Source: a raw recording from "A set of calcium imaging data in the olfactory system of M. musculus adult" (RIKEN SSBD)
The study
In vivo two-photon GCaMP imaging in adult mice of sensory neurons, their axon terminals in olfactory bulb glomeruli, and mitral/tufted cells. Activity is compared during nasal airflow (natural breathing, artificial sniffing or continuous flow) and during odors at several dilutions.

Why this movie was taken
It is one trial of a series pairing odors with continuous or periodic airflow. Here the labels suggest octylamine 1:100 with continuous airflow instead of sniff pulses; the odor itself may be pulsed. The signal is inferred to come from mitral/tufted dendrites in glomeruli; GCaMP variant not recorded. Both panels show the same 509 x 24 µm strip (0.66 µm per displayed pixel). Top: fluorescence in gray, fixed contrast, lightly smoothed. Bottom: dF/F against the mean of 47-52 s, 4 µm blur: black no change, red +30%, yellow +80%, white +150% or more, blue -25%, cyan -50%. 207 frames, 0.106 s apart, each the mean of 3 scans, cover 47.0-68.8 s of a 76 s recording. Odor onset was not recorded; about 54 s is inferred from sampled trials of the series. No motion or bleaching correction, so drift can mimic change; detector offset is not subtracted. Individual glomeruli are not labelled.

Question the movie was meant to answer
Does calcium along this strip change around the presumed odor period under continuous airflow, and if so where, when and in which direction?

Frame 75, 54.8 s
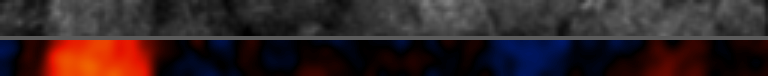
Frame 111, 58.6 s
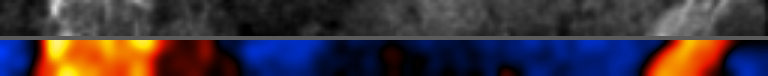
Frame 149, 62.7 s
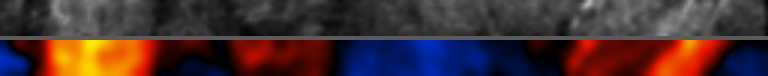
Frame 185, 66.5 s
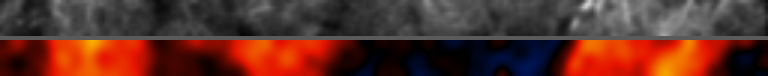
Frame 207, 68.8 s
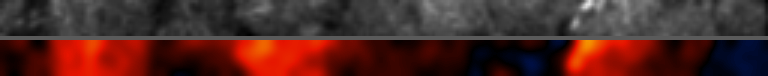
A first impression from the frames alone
The bursts and the later plateau use different subcompartments of the same glomerulus. Seen: from the second burst (55.7 s) to 60.7 s, the strongest dF/F is in a few patches at the tuft's borders and upper interior. In the plateau after 61.9 s those patches no longer stand out, and a narrow stripe about 10-15 µm wide crossing the strip is strongest, clearest at 62.6-65.0 s and also visible as a thin line in raw fluorescence. The close-up shows the maximum moving from one side to the middle. The notes treat the tuft as one unit with unchanged borders. Inference: different sister mitral or tufted dendrites, or different juxtaglomerular cells, probably carry the odor-period bursts and the after-response, so the plateau is not simply the same cells firing on. The stripe could be a single apical dendrite. A small focus shift across the turnover is the main alternative.

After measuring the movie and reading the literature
One glomerulus shifts its active parts after odor
Within one scent-processing unit of a mouse's brain, thin processes at the edge glow most during rhythmic bursts to an odor, while a different thin interior process glows most in the slow after-response, in both of two trials with steady airflow.

Said first: cell identity is untested, an axial focus shift is only indirectly tested, the source paper was not accessible, and everything below is one tuft in two continuous-flow trials, probably in one animal.

A glomerulus collects axons of one receptor type and the dendrites of several sister output cells. The claim was that odor-period bursts and the later plateau light up different parts of one tuft. That is confirmed in 2 of 2 continuous-flow trials. With templates from the other trial, 9 of 9 later bursts and 24 of 24 plateau frames in each trial fall on the expected side.

From the second burst on, processes at the tuft's borders dominate: the left one reaches 3.4 times the interior flanks, against 1.5 in the plateau. A thin stripe goes the other way, from 0.91 to 1.81 times its flanks. Burst and plateau maps correlate at 0.27 although each repeats at 0.97 or better, and the interiors alone at -0.13. The stripe is 5-7 um wide and at one place in all four trials, about the calibre of a dendrite.

The first burst is different again. It lacks the later border pattern, and I first read it as the plateau pattern. A control corrects this: its interior map mostly follows resting brightness (r 0.84-0.89), and its remaining match to the plateau is moderate in continuous flow (0.53) and weak in periodic flow (0.29, 0.12). It is better called a near-uniform rise. The burst/plateau difference survives the same control.

Averaging and display cannot give this, because they treat pixels alike while flanks fall (46 to 34) and the stripe rises (43 to 60). The same point argues against one shared signal with a slow indicator. A reference region keeps its sharpness and fine structure across states, and lateral offsets there are at most 0.20 um; a more active neighbouring region changes more.

In periodic airflow the bulk bursts vanish after the first, yet border processes still fire while the stripe is below baseline; the plateau map returns, with a smaller stripe excess (1.43-1.45). The parts are thus separable, most simply different cells. Sister mitral or tufted dendrites fit, but the borders could be juxtaglomerular cells or enter from next door, since the left border shares residual activity with neighbouring processes (0.35-0.68).

Diversity among sister tufted cells of one glomerulus is known (PMC6597857), as are ON and OFF juxtaglomerular cells (PMC3578271). What I did not find is a within-tuft map that changes order between bursts and after-response. It is a well-measured new case of a known principle.

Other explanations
1. Focus shift (about 5%). Against: lateral offset <=0.20 um in mid and right reference regions in continuous trials; reference x500-570 keeps sharpness (main 0.100 rest, 0.098 bursts, 0.106 plateau) and fine structure (r with rest 0.92 in bursts, 0.94-0.95 in plateau). For: the nearer neighbour region, itself active, changes more (r 0.83-0.85 in bursts), the left region shows 0.26-0.33 um in bursts, and there is no z-stack.

2. Indicator kinetics or nonlinearity on one shared signal (about 5%). Against: stripe and flanks change in opposite directions; first and second bursts are similarly brief but differ in map. For: borders decay slowly between bursts.

3. Border processes belong to a neighbouring glomerulus or to periglomerular/external tufted cells (about 35%). For: active when this tuft is silent in periodic flow; shared residual with the neighbour. Against: they join the first burst and plateau of this tuft, the neighbour's process barely does in the plateau (6.5). This changes the cell identity, not the observation.

4. Mixed receptor input (microdomains) in the tuft (about 5%): not tested with other odors.

5. Noise, saturation, averaging or display (<2%). Three-scan averaging and smoothing act equally on all pixels at all times; the opposite change of stripe and flanks survives any gamma or offset; split-half r 0.98-0.99. The color panel's blur made the stripe look wider, and its white ceiling hides border peaks; I used the gray panel.

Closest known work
Nearest, PMC6597857 (opened, passages): two-photon imaging in mouse; sister superficial tufted cells of one glomerulus differ in latency and duration after inhalation. Same: functional diversity within one glomerulus. Left as new: a within-tuft map that changes order between rhythmic bursts and after-response in the same trial.

PMC5890244 (opened, passages): sister M72 cells give temporally diverse responses; electrophysiology, first sniff only.

PMC3578271 (opened, passages): juxtaglomerular cells with ON and OFF responses, about 80% within 20 um of the border. Same: ON and OFF in different cells. Differs: somata, not processes inside the tuft.

PMC6265328 (opened, passages): microdomains in OMP-null glomeruli, in sensory axons and across odors, not over time in one trial.

PMC8059884 (opened, passages): tuft glutamate and calcium at whole-glomerulus level, including slow returns after offset.

PMC6397951 (opened, passages): its title and abstract concern juxtaglomerular onset latencies specific to a glomerulus.

PMC3208311 (Dhawale 2010): not in the open collection; known only from citations in checks.

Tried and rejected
Own claim withdrawn: that the first burst uses the plateau's cells. First-burst interior maps follow resting brightness (r 0.84-0.89); first-plateau interior correlation falls from 0.76 and 0.80 to 0.53 and 0.53 in continuous trials, and from 0.75 and 0.65 to 0.29 and 0.12 in periodic trials, once rest is removed. The stripe/flank ratio of the first burst (1.17, 1.28) is about that at rest (1.17, 1.22).

The burst/plateau difference survives the same control: partial r -0.41 and -0.39 in continuous trials.

Lateral shift, scaled copies, saturation and duplicates, one shared signal: rejected. NMF gave separate border and stripe components but they leak resting signal, so not relied on. Baseline fluctuation maps too noisy in continuous trials (split-half 0.51, 0.06).

